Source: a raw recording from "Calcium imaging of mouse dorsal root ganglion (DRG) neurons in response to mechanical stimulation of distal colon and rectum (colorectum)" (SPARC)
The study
The authors remove mouse colorectum with its spinal nerves and dorsal root ganglia (DRGs, T12 to S1) still attached, stimulate the colorectum mechanically and chemically, and image the ganglia to find which neurons respond and where they lie.

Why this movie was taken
It is one of many recordings, each of one ganglion during one stimulus; nobody chose it for its content. It shows the L5 DRG of a female mouse, 18.5 weeks, zymosan group. VGLUT2 sensory neurons express GCaMP6f (brighter when calcium rises). The file name suggests graded distension (15 to 60 mmHg steps); onset times are not recorded. Widefield, about 35 s (timed from this mouse's other recordings), 175 frames, one in 12 kept, so brief events can be missed. Scale unknown. Top: fluorescence as deposited, reduced in size. Bottom: same field, aligned, each spot's rise over baseline relative to its surroundings (black none, white 4%), lightly smoothed; it hides whole-field changes, and movement, focus shifts or debris can light it up. Rings or crescents there are probably dust. Few of a ganglion's neurons serve the colon.

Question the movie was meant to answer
Do any neurons in this ganglion change their calcium signal during the stimulus, and if so where and when?

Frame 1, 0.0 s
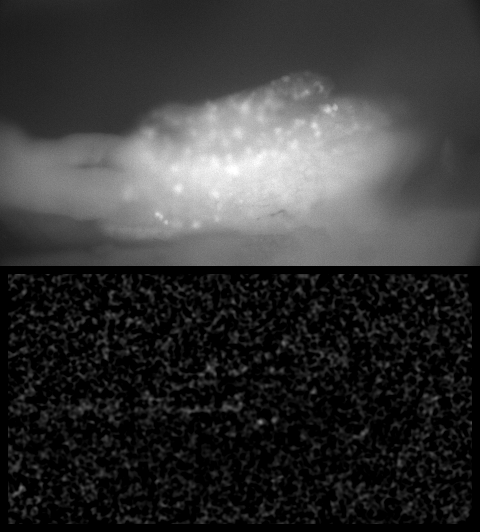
The L5 ganglion houses the cell bodies of sensory neurons, each sending one axon branch to the periphery and one to the spinal cord. It appears as a swollen mass of rounded somata continuous with a smoother axon bundle, though the frame alone cannot say whether that is root or spinal nerve. When distension stretches the colorectal wall, mechanosensitive endings depolarise and fire. Spikes that invade the soma open voltage-gated calcium channels, and GCaMP6f brightens within a fraction of a second, then fades over roughly a second or more as calcium is cleared. In other studies, colonic zymosan sensitises these afferents, so responses here could be exaggerated. Few are expected, however: most L5 neurons serve hindlimb and other somatic targets, while colonic afferents concentrate in the thoracolumbar and lumbosacral ganglia on either side.

The ganglion now looks quiet. Many somata glow steadily, and small clusters near its edges stand out, but resting brightness probably reflects indicator level, depth and, in some cells, high calcium from dissection damage; it is not evidence of firing. The rise-over-baseline map shows only noise-level speckle, a faint streak along the ganglion that looks like slight movement, and two weak spots too dim to call responses. Whether pressure has already been applied is unknown.

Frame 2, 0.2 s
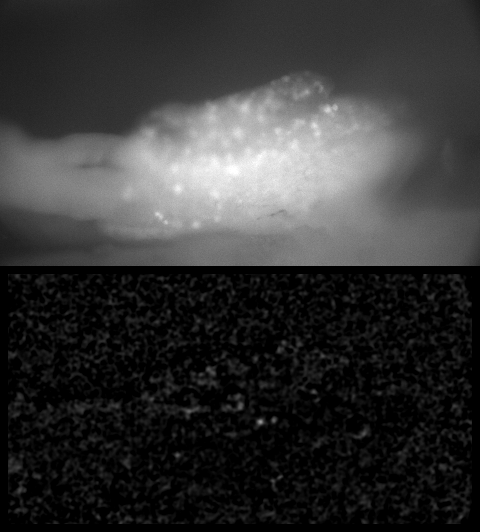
The ganglion still shows no clear response. The same two spots in its middle stay faintly lit, one slightly stronger. Because they hold their positions, they are unlikely to be random noise as I first allowed. They could be two somata with calcium a little above baseline, perhaps from low-rate firing or slow recovery from earlier activity, but a small movement of bright tissue would look similar at this strength.

A few other faint patches lie on or beside brightly glowing somata, and the streak along the ganglion persists, which fits slight displacement better than several neurons firing together. GCaMP6f needs only tens of milliseconds to begin brightening after a spike, so a strong burst in this interval should have begun to show. Single spikes, or neurons deep in the ganglion, could still go undetected. This silence therefore does not reveal whether the colon is being stretched.

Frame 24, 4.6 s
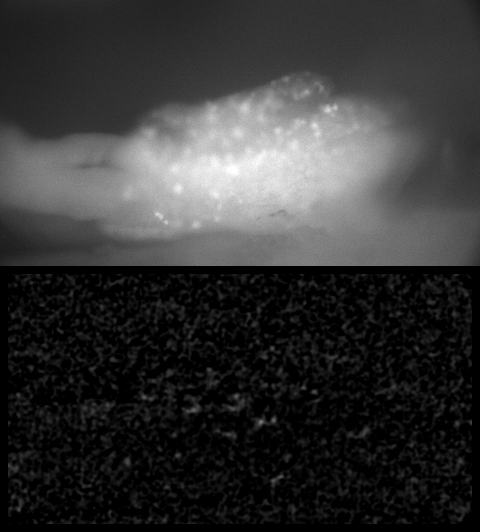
One small neuron fires briefly here, the first convincing calcium transient in the ganglion. It lies between two steadily bright somata, on the flank away from the upper margin. Its soma brightens within about 0.2 s at 1.2 s, peaks near 1.4 s at roughly 1.5% above its surroundings, and fades over the next one to two seconds. It fills as a small spot while nothing nearby shifts, so movement is a poor explanation. In other DRG imaging, single spikes raise GCaMP6s in about 200 ms and the signal decays with a time constant near 700 ms (PMC5898788), so this suits one or a few spikes. Whether stretch caused it is unknown; a brief spontaneous discharge would look the same.

The two mid-ganglion spots stay at nearly the same faint level, without rise or decay. Steady low-rate firing could hold calcium at such a plateau, but patches elsewhere along the ganglion and axon bundle also keep their places, and that shared behaviour fits a small, lasting displacement of bright tissue. No colonic afferent near the surface builds up the sustained signal that continued firing during stretch should give.

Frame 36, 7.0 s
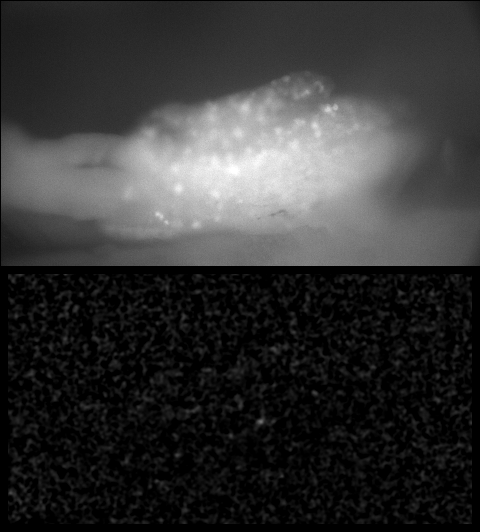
The ganglion gives no new spike-driven response, and most of its faint steady signals now look like movement. Patches on several somata and along the axon bundle persist until about 6.6 s, then nearly all fade together by 7.0 s. Independent neurons would not be expected to clear calcium in step like this, and the whole ganglion image shifts slightly at the same moment, with a thin blank margin appearing at the frame edge. A small tissue displacement, or a correction for one, explains both. The displacement I called lasting was therefore temporary. Tugging through the attached nerves as the colon is stretched could cause it, but so could bath flow.

One of the two mid-ganglion spots survives while its neighbour disappears. That makes it the best candidate for a soma holding steadily raised calcium, perhaps from low-rate firing, though it is weak, has not risen, and may still be residual misalignment.

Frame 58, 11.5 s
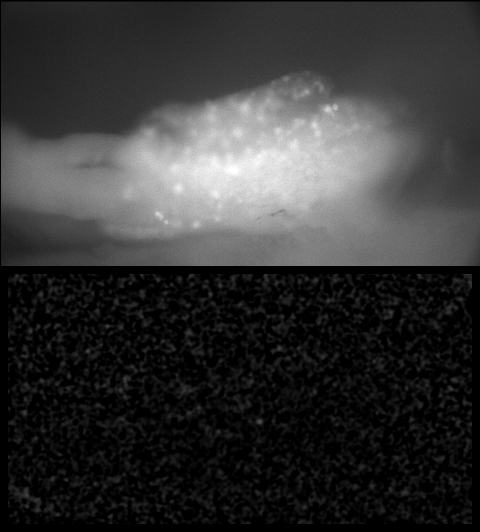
The ganglion shows no neuron starting a new calcium response, and its one mid-ganglion candidate soma is fading rather than firing harder. The mid-ganglion spot holds its place throughout but is weaker by 11.5 s, with no new rise. It stays while a thin line along the ganglion's upper margin appears at 7.8 s and is largely gone by 9.3 s. A signal that traces the tissue edge is best explained by another small displacement, and because the spot does not come and go with it, residual misalignment is a somewhat weaker explanation for the spot.

In other work, sensory somata can clear a large calcium load over many seconds as mitochondria slowly release what they took up, so a slow decline could be such a tail of earlier activity. Waning low-rate firing or slow focus drift would look the same. Nothing here marks a distension step.

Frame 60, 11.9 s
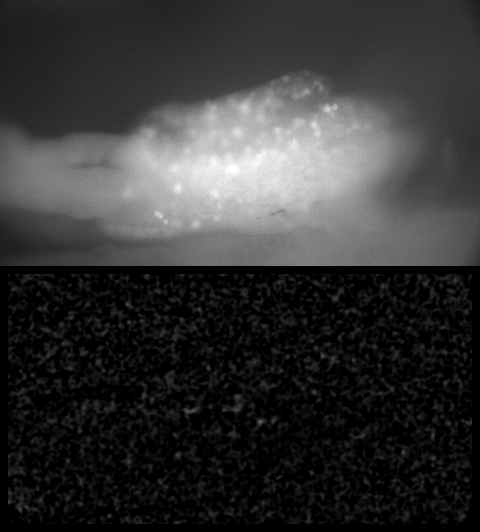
The ganglion shows no new neuronal response here; the returning signals again look like displacement. Two weak, flattened patches in its bright middle come back at 11.7 s, in the places they held until about 6.6 s, and persist at 11.9 s, while a faint signal returns where the candidate soma's lost neighbour had been. Near-simultaneous onset could mean that a shared input made several neurons fire, but the thin blank margin at the frame edge disappears at the same time. That reverses the shift at 7.0 s, when the same signals faded, so bright edges or dust moving slightly against the tissue explain both changes more simply than calcium entering and leaving.

The candidate soma behaves differently: it stays lit through the shift and does not come and go with its neighbour. At 11.9 s it remains well below its level of the first seven seconds although the alignment is now the same, so its slow fade is not set by displacement and still fits falling calcium. A gentle pull through the attached nerves could move the ganglion, but nothing here identifies a distension step.

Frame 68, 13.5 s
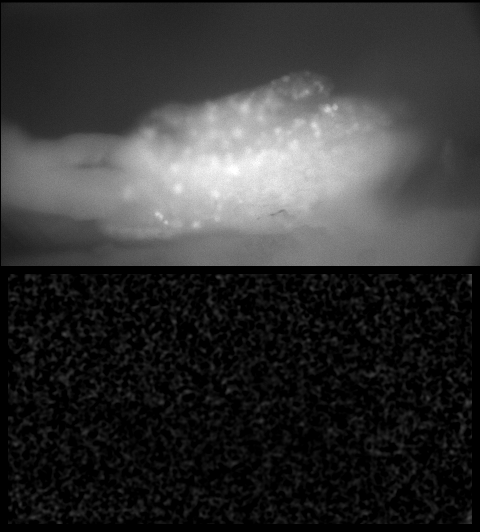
The ganglion shows no neuron starting to fire, and most of its faint signals again behave as displacement. The two patches in the bright middle, the candidate soma with its neighbour, and a faint band along the axon bundle all hold nearly steady to 12.9 s. By 13.3 to 13.5 s the patches, the neighbour and the band have almost vanished together. A large soma can stop firing abruptly, but separate neurons and axons would probably not all clear their calcium within the same fraction of a second. The blank margin has returned at the frame edge, so the tissue or its alignment has shifted again.

The candidate soma dims at the same time but is not lost: a weak trace remains in its place at 13.5 s, at a little over half its strength of a second earlier. Part of that drop may come from the shift; the rest continues a decline that began before it. A slow calcium tail or waning low-rate firing therefore remains possible. Repeated small shifts could reflect pulling through the nerves or bath flow, but they do not date a distension step.

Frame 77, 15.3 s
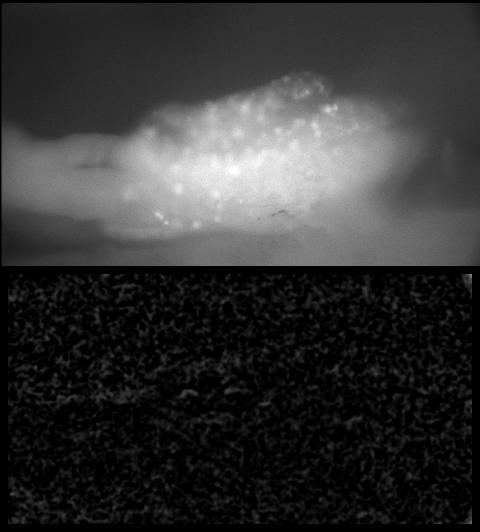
The ganglion shows no neuron with a new spike-driven response. From 13.7 to 14.1 s, two weak arcs appear at mid-ganglion together with a faint band along the upper margin of the axon bundle, and all of them hold to 15.3 s with only flicker. Calcium entering through the soma membrane spreads through the cytoplasm within a fraction of a second, so a firing neuron should brighten as a filled disc. Thin arcs, now on the side of the earlier flattened patches nearer the ganglion's upper margin, fit dust that no longer lines up with the tissue, or the displaced edges of bright cells. The edge-tracing band and a larger blank frame margin point the same way.

The arcs say nothing against the candidate soma, which lies elsewhere and keeps fading as a weak trace, as a calcium tail or waning firing would. A colonic afferent firing throughout stretch should have built up signal over this interval, so either none near the surface is strongly driven or the stretch is subthreshold or absent.

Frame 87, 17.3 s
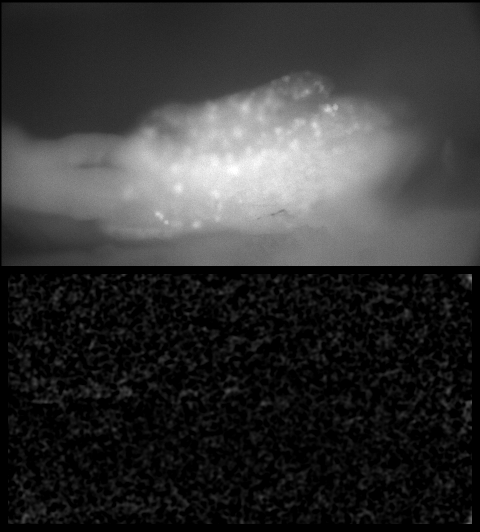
The ganglion stays quiet for another two seconds, and no soma shows a spike-driven rise. The two mid-ganglion arcs flicker and end slightly fainter, without ever filling into discs as calcium spreading through a cell body would. The band near the upper margin of the axon bundle also persists, varying only in strength. Many axons firing together could brighten a bundle, but they should light it through its width and probably bring some somata with them. A signal confined near the margin therefore still fits slight displacement better.

My 15.3 s note left out rapidly adapting afferents, which in other studies fire mainly as stretch begins and then fall silent. Their somata would not build up signal during a steady hold, so quiet here does not exclude maintained pressure. A strong onset burst should still leave a calcium tail lasting several frames, and none appears, so a new step that strongly drives neurons near the surface is unlikely in this interval.

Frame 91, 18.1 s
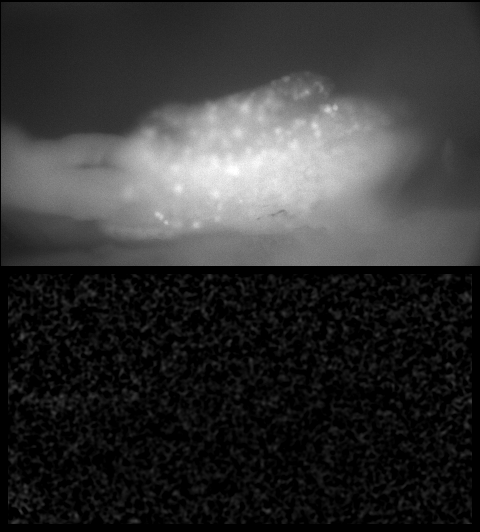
The ganglion is not responding, and losing its last faint signals leaves no soma detectably bright. The two mid-ganglion arcs strengthen slightly to 17.7 s, weaken together with the axon-bundle band by 17.9 s, and are essentially gone at 18.1 s, when only a diffuse trace remains along the bundle. The candidate soma has faded out too, but gradually over the preceding seconds. Faint signal at the edge of the field, where there are no neurons, fades with the arcs. Calcium clearance in separate somata and axons cannot explain that shared loss, so slight displacement easing back remains the better reading.

This is the third such disappearance, after those near 7 and 13 s, at irregular intervals. The excised tissue has no breathing or heartbeat to move it. Colonic contractions are probably weak if the bath matches a very similar earlier preparation, which contained nifedipine (PMC6513768), a drug that relaxes gut smooth muscle; bath flow, handling or distension itself are likelier. With displacement signals now minimal, a moderate transient in a superficial neuron should be easier to see, and none appears. A cell firing steadily since before the recording could be hidden within its own baseline.

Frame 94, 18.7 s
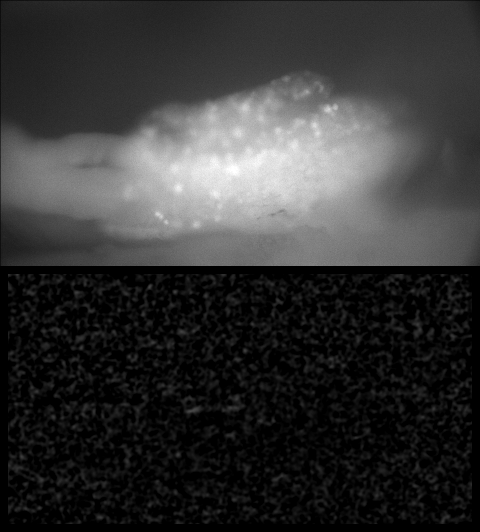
The mid-ganglion candidate soma brightens again, the first rise seen in that cell. Faded out at 18.1 s, it returns as a small filled spot at 18.3 s, strengthens by 18.5 s and holds to 18.7 s. A rise within about 0.4 s suits a neuron beginning to fire. The frame alignment also changes over this interval, however, so a contribution from displacement cannot yet be excluded.

Two flattened streaks appear elsewhere in the bright middle at the same time: one barely visible at 18.3 s and clearer by 18.5 s, with a fainter partner beside it. They stay narrow and lie along the same line, where calcium entry should fill each rounded soma, and the blank frame margin shrinks as it did when the same patches appeared at 11.7 s. Displacement remains the better explanation for these two. The faint trace along the axon bundle does not strengthen, so nothing suggests a volley of incoming spikes. If the soma is firing, the signal should outlast the next shift.

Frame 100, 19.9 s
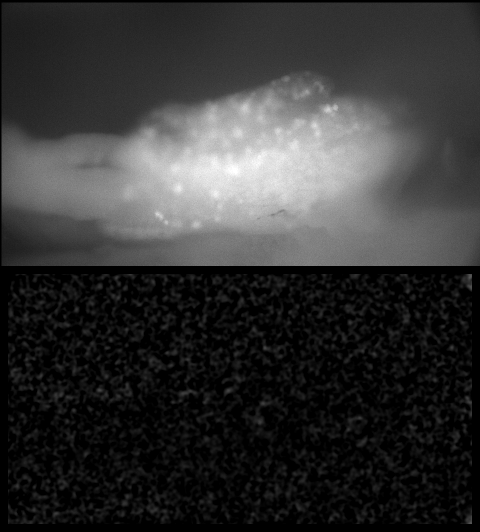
The mid-ganglion candidate soma stays bright through another shift, which makes a real calcium rise in one neuron likely. It still glows at 19.9 s, when the ganglion has returned to the alignment it had near 17.5 s, and there it is about 1% brighter than it was then. Displacement should have restored the earlier level. A second or more of maintained signal fits repeated low-rate firing better than a single spike.

The two streaks in the bright middle now behave as calcium would not. They hold with little change to 19.3 s, the stronger one curving like the lower rim of a circle. They weaken by 19.5 s and are nearly lost by 19.7 s. At 19.9 s a faint pair reappears, with both partners offset by a similar distance toward the ganglion's upper margin, just as a blank margin opens at the frame edge. Calcium would rise and fall in place within each cell body, whereas a sideways shift lights one rim of a round object and then, on reversing, the opposite rim. Dust shadows fit this best. They lie apart from the candidate soma and say nothing against it. Nothing here reveals a distension step.

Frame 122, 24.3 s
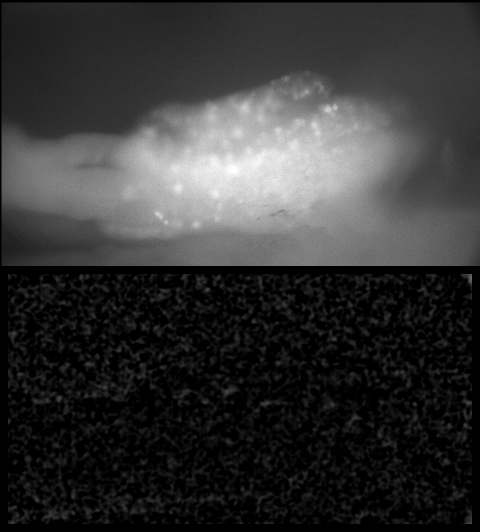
The mid-ganglion neuron now loses its raised calcium. Its signal holds near its peak to about 21 s, then declines over the next three seconds to almost the level it had before the rise at 18.3 s. The alignment does not change over this interval, so the fall cannot come from displacement, and the spot dims in place as a soma clearing calcium would. So slow a return fits firing that wanes, or slow clearance, better than one brief burst. No other soma fills with signal.

The mid-ganglion arches waver but keep the upper-rim position they took at 19.9 s. The band along the axon bundle's upper margin returns by 20.7 s and also varies, with a darker strip just beneath it. A volley of spikes should brighten axons through the bundle; a bright line beside a dark one is what a slightly shifted edge gives.

One neuron's slow rise and fall cannot be assigned to stretch without pressure timing. If the colon is being stretched, the silence of the rest could mean that they serve other targets, or are mechanically insensitive afferents, some of which inflammation can recruit (PMC6288476).

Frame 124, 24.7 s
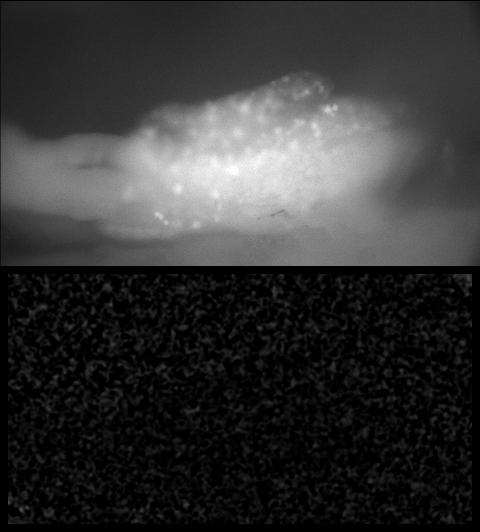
The ganglion shows no new response, and the loss of its last faint signals uncovers no other soma with a calcium tail. The mid-ganglion arches and the band along the axon bundle weaken together at 24.5 s, and by 24.7 s little more than speckle remains. Somata and axons differ in volume and calcium-handling machinery, so such quick, shared clearance is unlikely. The blank frame margin narrows as the signals go, which again fits slight displacement. At 7.0 and 13.3 s similar signals vanished as the margin opened, so the tissue is probably passing through its baseline alignment from opposite sides, consistent with the rim reversal at 19.9 s.

The neuron that brightened at 18.3 s has nearly returned to where it started, so its raised calcium lasted about five seconds. A superficial neuron that had fired strongly within the last second or so should still glow above baseline in this quiet view, and none does. Weak, deep or long-steady firing could still be missed, and colonic pressure remains unknown.

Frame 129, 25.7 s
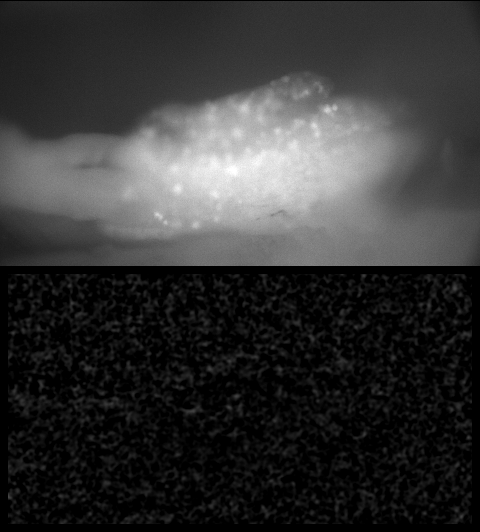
The ganglion shows no new neuron firing; the faint signal that returns to its middle behaves as the displacement reading predicted. A thin crescent is barely visible at 24.7 s, clearer by 24.9 s, and then holds to 25.7 s without growing or filling into a disc. It curves like a lower rim, whereas the arches before 24.7 s marked upper rims, and the blank frame margin has narrowed. A soma loading with calcium would brighten across its body and stay put, so this second reversal supports passage through baseline alignment and makes dust or a shifted bright edge the likely source.

The weak band near the axon bundle's upper margin also returns, but it does not reverse with the crescent. One rigid shift therefore cannot explain everything; perhaps the bundle flexes separately. A volley in its axons is not excluded by this, but no soma brightens with it, and colonic pressure remains unknown.

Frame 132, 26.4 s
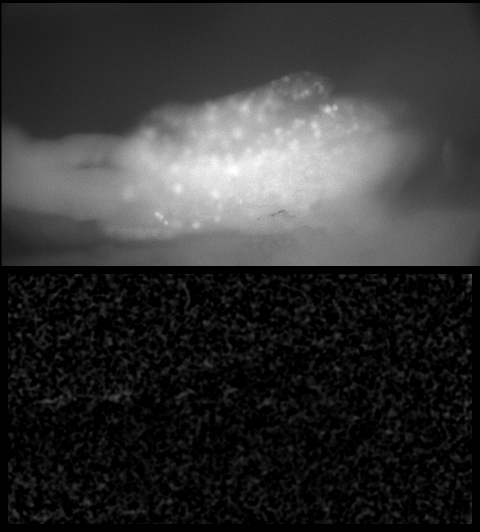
The ganglion has no newly responding neuron, and its mid-ganglion crescent reverses again. The lower-rim crescent holds to 25.9 s and nearly disappears at 26.1 s; by 26.4 s a thin streak lies slightly toward the ganglion's upper margin, as a blank frame margin opens. A small soma might lose calcium signal this fast, but its signal would not reappear on the opposite rim, so this repeats the displacement seen at 19.9 s.

Along the axon bundle's upper margin, the diffuse band weakens at 26.1 s, then sharpens into two segments with the reversal. At 25.7 s I treated the bundle as moving separately; this shared timing makes that less necessary. A volley should brighten more of the bundle's width. The lack of soma signal is weaker evidence against one, since in other work the axon's T-junction can block some spikes from entering the soma. Colonic pressure remains unknown.

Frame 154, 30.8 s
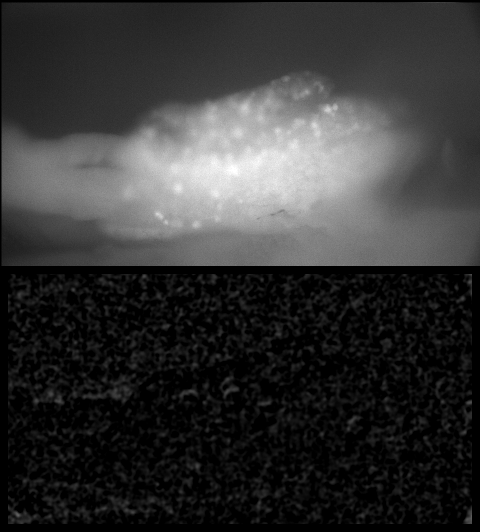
The small neuron that fired at 1.2 s fires again. Between its two bright neighbours on the flank away from the ganglion's upper margin, its soma brightens within about 0.2 s at 30.4 s, reaches roughly 1.5% above its surroundings at 30.6 s and is still lit at 30.8 s. The rise begins while the ganglion's alignment is steady and lies exactly where the first one did, so spikes in one neuron are the best explanation. If pressure is being stepped upward, a high-threshold colonic afferent could discharge late in the staircase, but a spike 29 s after the first could equally be spontaneous.

The mid-ganglion neuron that brightened at 18.3 s dims further, by about 1%, as if its calcium were still falling. Toward the ganglion's far end another small spot strengthens slowly from about 27 s by only 0.5%, too weakly to be sure of firing. The arches and the band along the axon bundle's upper margin hold with only flicker and never fill into discs; with the thin dark line along the ganglion's shoulder they fit a held displacement, like that after 19.9 s. Most other visible neurons stay unresponsive.

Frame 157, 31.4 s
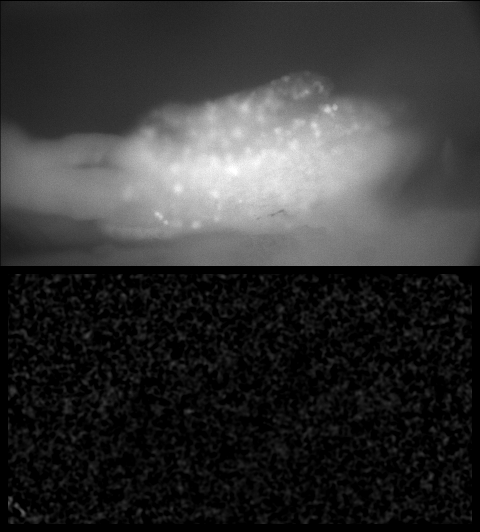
The small neuron that fired at 30.4 s clears its calcium here. Its signal drops by more than half by 31.0 s and is lost in the speckle by 31.4 s, a decay of well under a second that suits one or a few spikes rather than continued firing.

The other signals disappear for a different reason. The two mid-ganglion arches and the axon-bundle band hold to 31.0 s, weaken together at 31.2 s and are essentially gone at 31.4 s, as is the dark line along the ganglion's shoulder. Calcium clearance could dim somata or axons, but it would not also erase a dark tissue contour, and the blank frame margin narrows at the same time. The tissue is probably passing back through baseline alignment, as at 24.7 s. A barely visible speck below one former arch could be the start of another rim reversal, but is too close to noise to count.

This quiet view argues against a strong burst in any other superficial neuron during the last second or so. It says less about weak, deep or long-steady firing, and nothing about whether the colon is being stretched.

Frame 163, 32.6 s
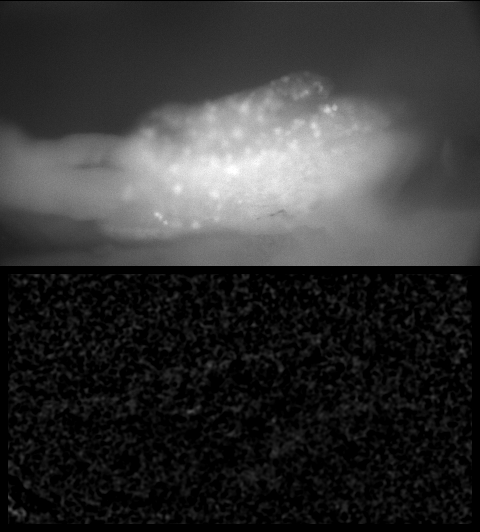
The ganglion has no new neuron responding, and the quiet that began at 31.4 s largely holds. The speck I judged too close to noise then was probably real: it wavers in the same place and is slightly clearer by 32.6 s, as a short, flat mark where the lower-rim crescent lay at 25.7 s. A soma taking up calcium should have filled and brightened over more than a second, so a small third rim reversal, from dust or a bright cell edge, remains the better explanation.

A faint haze over the half of the ganglion away from the axon bundle shifts and varies from frame to frame. Scattered light from deep neurons firing could look this diffuse, but it has no fixed centre and no sustained rise, so slight movement or uneven background is likelier. With little displacement signal to mask it, a strong response in a superficial neuron should have been visible; colonic pressure remains unknown.

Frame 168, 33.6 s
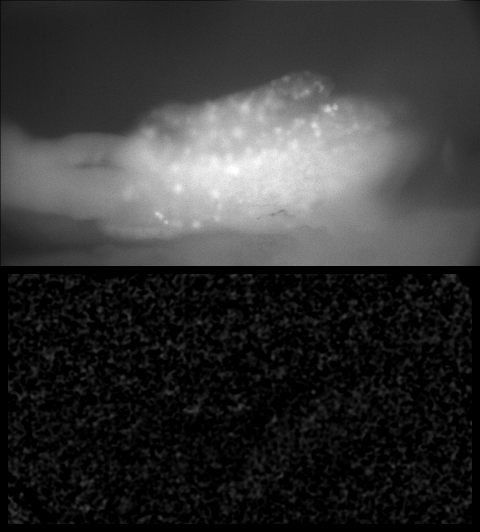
The ganglion has no new neuron responding, and its one clear signal behaves as a rim reversal should. The flat mark from 32.6 s curves into the familiar lower-rim crescent by 32.8 s, holds to 33.0 s, then dims and stays faint to 33.6 s with a weak partner beside it. A brief spike burst could give a similar rise and partial decay, but calcium would spread through the soma within this time, and the crescent never fills in. This supports my reading of the speck as a displaced dust shadow or cell edge.

The haze over the ganglion's far half keeps broadly to the same region, so at 32.6 s I overstated how much it wanders. Deep neurons firing together are therefore a little harder to dismiss, but it does not build up or resolve into somata, and a slight tilt or focus change remains likelier. Nothing here indicates a distension step.

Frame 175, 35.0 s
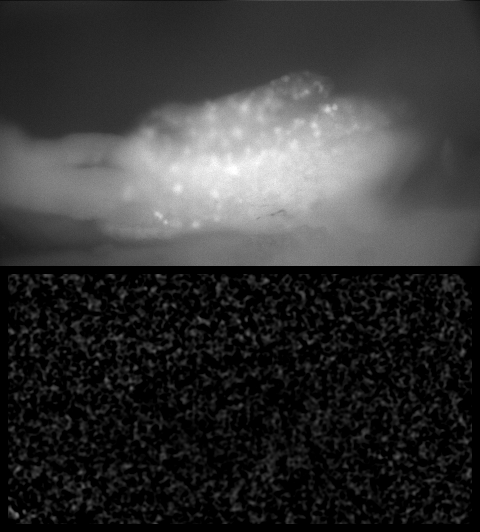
The ganglion reaches the end of the recording with no further neuron responding. The lower-rim crescent and its weaker partner waver in place to 34.6 s, fade by 34.8 s and cannot be made out at 35.0 s, never having filled a soma as calcium would. The mid-ganglion neuron is now nearly 3% dimmer than in the first seconds, in frames with the same alignment, so its loss of signal is real. Speckle strengthens everywhere in that last frame, including where there are no neurons, probably because less averaging is possible at the end, so noise may hide any weak response. The far-half haze persists to 34.8 s without resolving into somata, which still favours tilt or focus change over deep firing.

Across these 35 s two neurons probably changed their calcium: a small soma that fired briefly at 1.2 and 30.4 s, and the mid-ganglion soma that rose at 18.3 s between long declines. The arcs and bands fit displacement. Few colonic afferents were expected here; in a similar preparation only 0.9% of those recorded lay in L5, all high-threshold (PMC6513768). Without pressure timing, neither neuron can be called distension-sensitive, and the silence of the rest cannot rule out zymosan sensitisation.

